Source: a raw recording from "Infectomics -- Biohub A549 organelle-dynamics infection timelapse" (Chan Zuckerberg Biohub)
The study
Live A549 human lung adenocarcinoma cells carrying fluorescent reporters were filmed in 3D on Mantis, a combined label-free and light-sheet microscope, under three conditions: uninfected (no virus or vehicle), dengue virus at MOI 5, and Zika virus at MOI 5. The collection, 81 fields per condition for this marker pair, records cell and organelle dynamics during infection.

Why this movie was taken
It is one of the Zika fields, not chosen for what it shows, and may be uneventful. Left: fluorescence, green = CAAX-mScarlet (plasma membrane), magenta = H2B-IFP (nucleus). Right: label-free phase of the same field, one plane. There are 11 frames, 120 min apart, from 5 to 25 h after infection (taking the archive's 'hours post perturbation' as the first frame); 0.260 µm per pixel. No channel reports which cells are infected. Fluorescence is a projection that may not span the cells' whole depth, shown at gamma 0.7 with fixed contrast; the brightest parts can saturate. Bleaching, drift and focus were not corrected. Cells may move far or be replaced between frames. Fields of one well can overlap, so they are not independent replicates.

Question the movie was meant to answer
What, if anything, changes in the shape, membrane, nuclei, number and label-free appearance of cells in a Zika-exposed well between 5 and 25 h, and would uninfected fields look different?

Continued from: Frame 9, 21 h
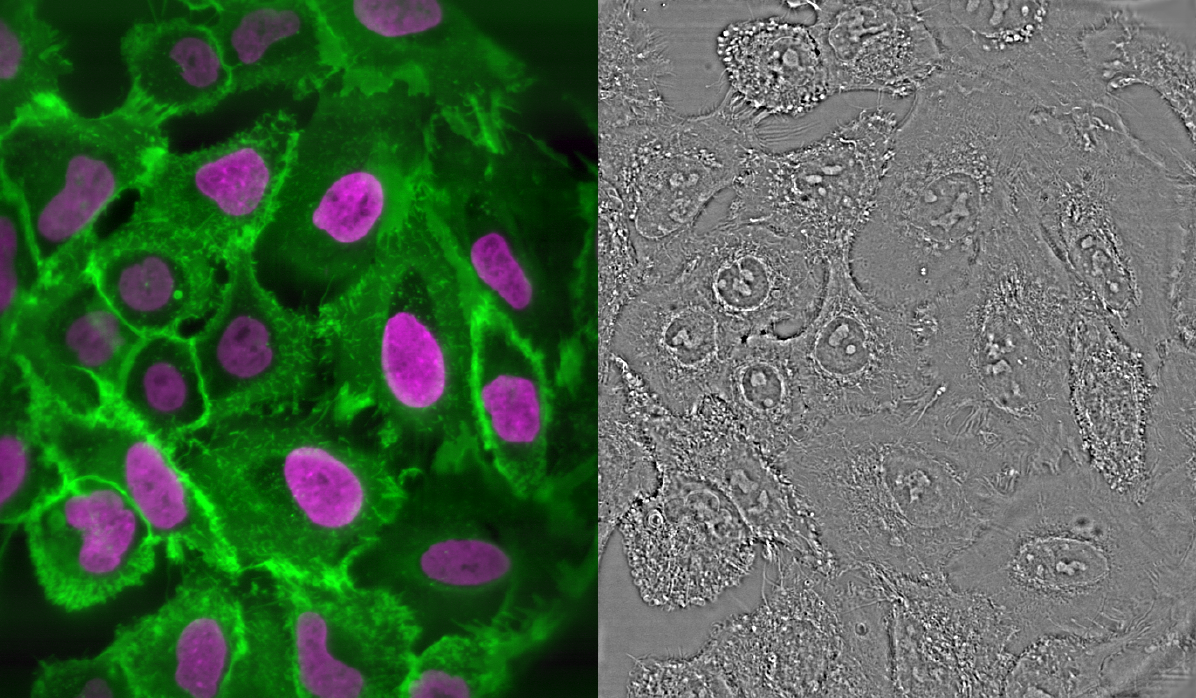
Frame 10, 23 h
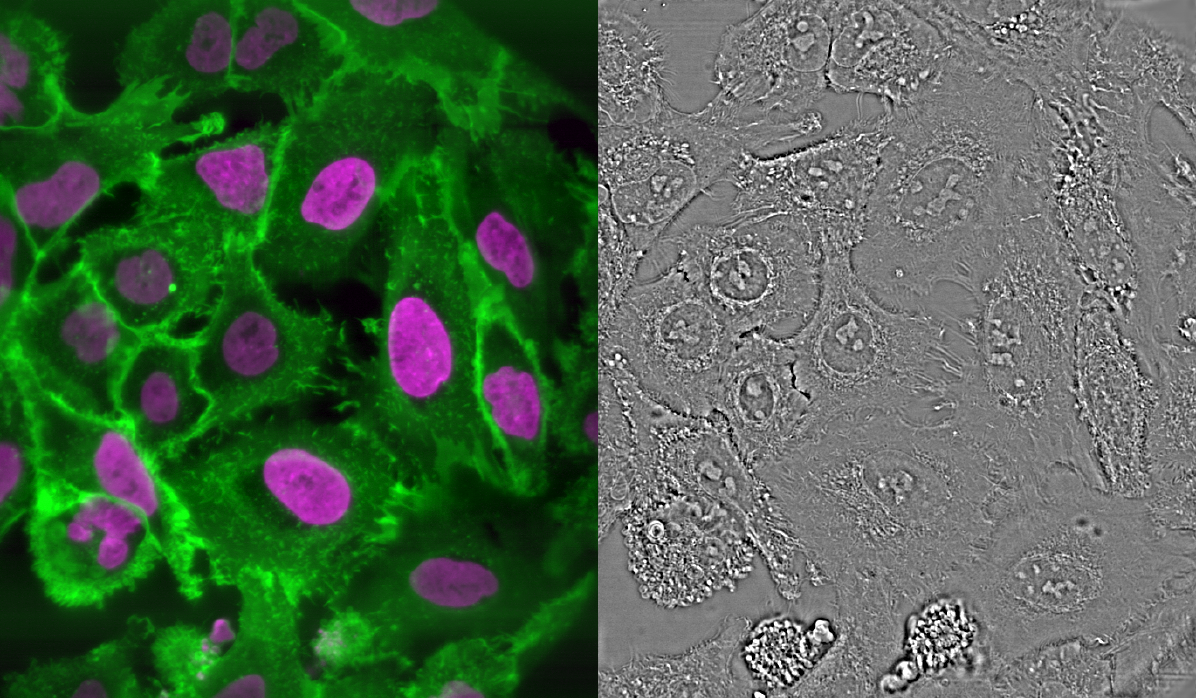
Cell death is now visible for the first time. Two rounded, blebbed, densely granular bodies lie near the lower edge, close to where two spread cells with intact nuclei lay at 21 h. One carries a small, compact H2B remnant and the other only faint, scattered H2B signal, suggesting chromatin condensation and breakdown, as in apoptosis. Those two cells probably died, but a live nucleus now lies between the bodies, so one may have moved and a corpse drifted in. In other work, the electrical impedance of Zika-infected A549 layers starts to fall at about 24 h as cells round up (PMC9431523), so these deaths would be early but plausible for virus; uninfected cultures can also lose cells.

The lower-left nucleus has deepened into a horseshoe of joined lobes around a cytoplasmic hollow, with rounded vacuole-like structures in phase. This strengthens the case for sustained deformation, by viral membranes or otherwise, but not for infection itself.

Elsewhere, cells stay viable: the foursome's gaps persist, its right-hand cell's edge is drawn into finger-like strands, probably by retraction, and the upper granular pair has flattened.

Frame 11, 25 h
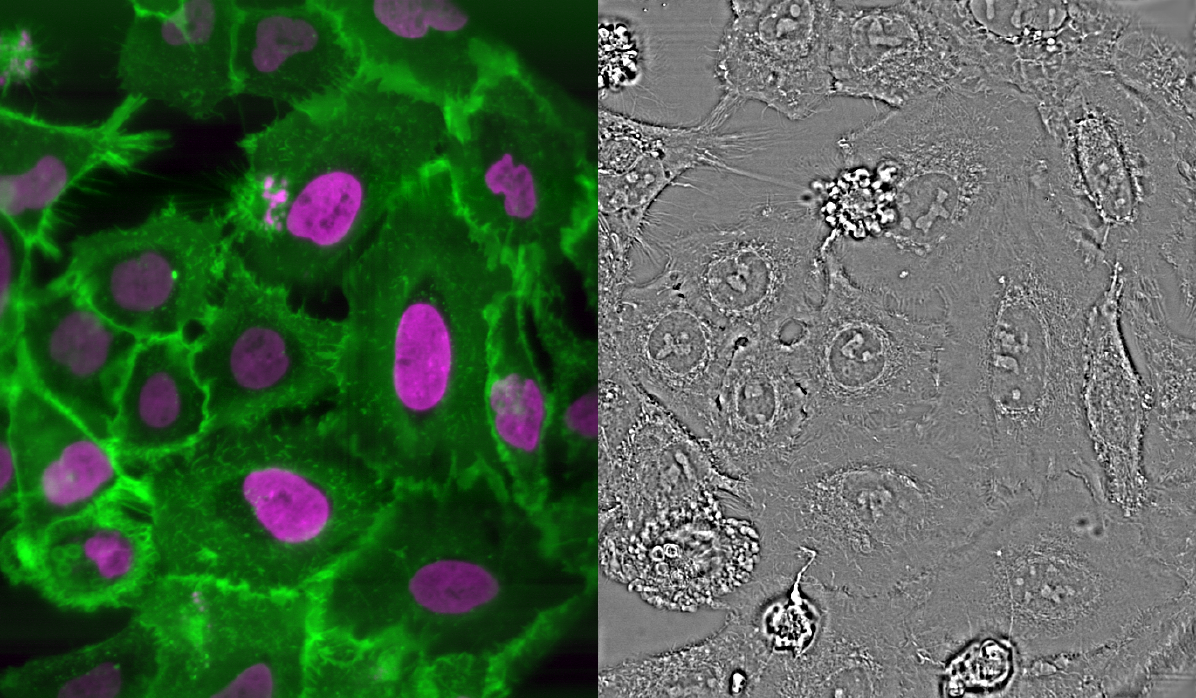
More cells are dying, at scattered sites in the field. The cell just above the foursome, spread with an intact wedge-shaped nucleus at 23 h, has apparently collapsed into a blebbed body with bright H2B fragments, resting against its neighbour's intact nucleus. Chromatin breaking up within two hours fits apoptosis, though no caspase marker confirms it. Thin fibres cross the vacated gap, probably adhesions left by retracting membranes. At the upper left, a spread granular cell has likewise been replaced by a blebbed body with fragmented H2B. The two lower corpses have changed or shrunk.

Survivors respond by spreading: the foursome's upper cell ruffles toward the gap and the group's internal opening narrows, so its loosening was partly reversible. The lower-left cell is still attached but changing fast. Round vacuoles, some outlined by CAAX, now fill the hollow, its rim is beaded with coarse granules, and its H2B covers only about a third of its 21 h area without growing brighter. That argues against simple condensation; the nucleus may have rotated partly out of the projected depth or be breaking down.

Late death is the clearest change since 5 h and fits Zika cytotoxicity. Three uninfected fields on the same schedule show no comparable H2B-fragmented corpse this late, which supports a viral cause, though they come from a single well.

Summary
These A549 cells are a loose epithelial sheet in which protrusion, contractile tension and adhesion continually compete. From 5 to 13 h they spread, migrated and met across open space. A CAAX-bright granular cell became a polarised migrator (about 32 µm between 7 and 9 h) and crossed the central gap, so its early appearance was not a path to death; its large-nucleus neighbour followed. By 17 h cells from both sides had closed much of that gap. From 19 to 21 h the balance shifted toward retraction: the large-nucleus cell withdrew, and a compact group of four, coherent since 5 h, loosened while its nuclei slowly enlarged. A lower-left cell kept an indented nucleus from about 13 h, a horseshoe at 23 h, and by 25 h held vacuoles beside a much-reduced H2B patch. Blebbed corpses first appeared at 23 h; by 25 h four lay in the field, some with fragmented H2B, suggesting apoptosis. These deaths are clustered in time but scattered in place, and most neighbours stayed spread with intact nuclei. No mitosis was caught.

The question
The movie answers the question partly, and other fields help. Shape and membrane borders changed throughout (11, 15 and 21 h), largely as ordinary migration and contact, and three uninfected fields do the same. Phase granularity rose and fell as cells narrowed and spread, and coarse phase texture also increases late in uninfected fields, so it is a poor infection marker. Indented or lobed nuclei occur in uninfected fields too. Nuclei in view rose from about 18 to 24 by 19 h and fell to about 20 by 25 h, though cells crossed the field's edges. Late death is the clearest difference: two other Zika fields of this well also gain blebbed corpses from 19–21 h, while the uninfected fields show no comparable H2B-fragmented corpse late and several divisions, some as late as 21–23 h. This fits Zika cytotoxicity, at the early end of the impedance decline reported from about 24 h in A549 layers (PMC9431523). It is not proof: each condition is one well, and no marker shows which cells are infected.

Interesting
1. The lower-left cell's nucleus folds around a hollow containing vacuoles and CAAX haze. In other cell lines Zika's ER-derived replication compartment forms a ring beside the nucleus, around the centrosome and with Golgi on its surface (PMC13517270), so a viral compartment and a Golgi–centrosome region would sit in the same place; contraction is another cause. Confidence is high that the deformation persists and low for its cause. Double-stranded RNA or NS3 staining with ER, Golgi and centrosome markers would test it.

2. No division was caught in 20 h among roughly 20 cells, although the same two-hour sampling caught several in three uninfected fields. The clear mitotic figures in the other two Zika fields came by 9 h. This could mean infection slows the cycle, or chance, since the upper pair at 19 h could be unseen daughters. Confidence in real slowing is low to moderate. FUCCI reporters and faster sampling in all three conditions would test it.

3. The foursome's nuclei stayed H2B-dim but not small: their combined area about doubled from 7 to 25 h, while two tracked neighbours' nuclei grew by about two-thirds. Growth after a recent division and flattening could both contribute. Each carried roughly a third or less of those neighbours' total H2B, more than a cell-cycle difference in DNA allows, so the four are probably related cells with low reporter expression. Confidence is high in the enlargement, moderate in kinship and low in any link to survival. DNA-content measurement, lineage tracking and viral staining would test it.

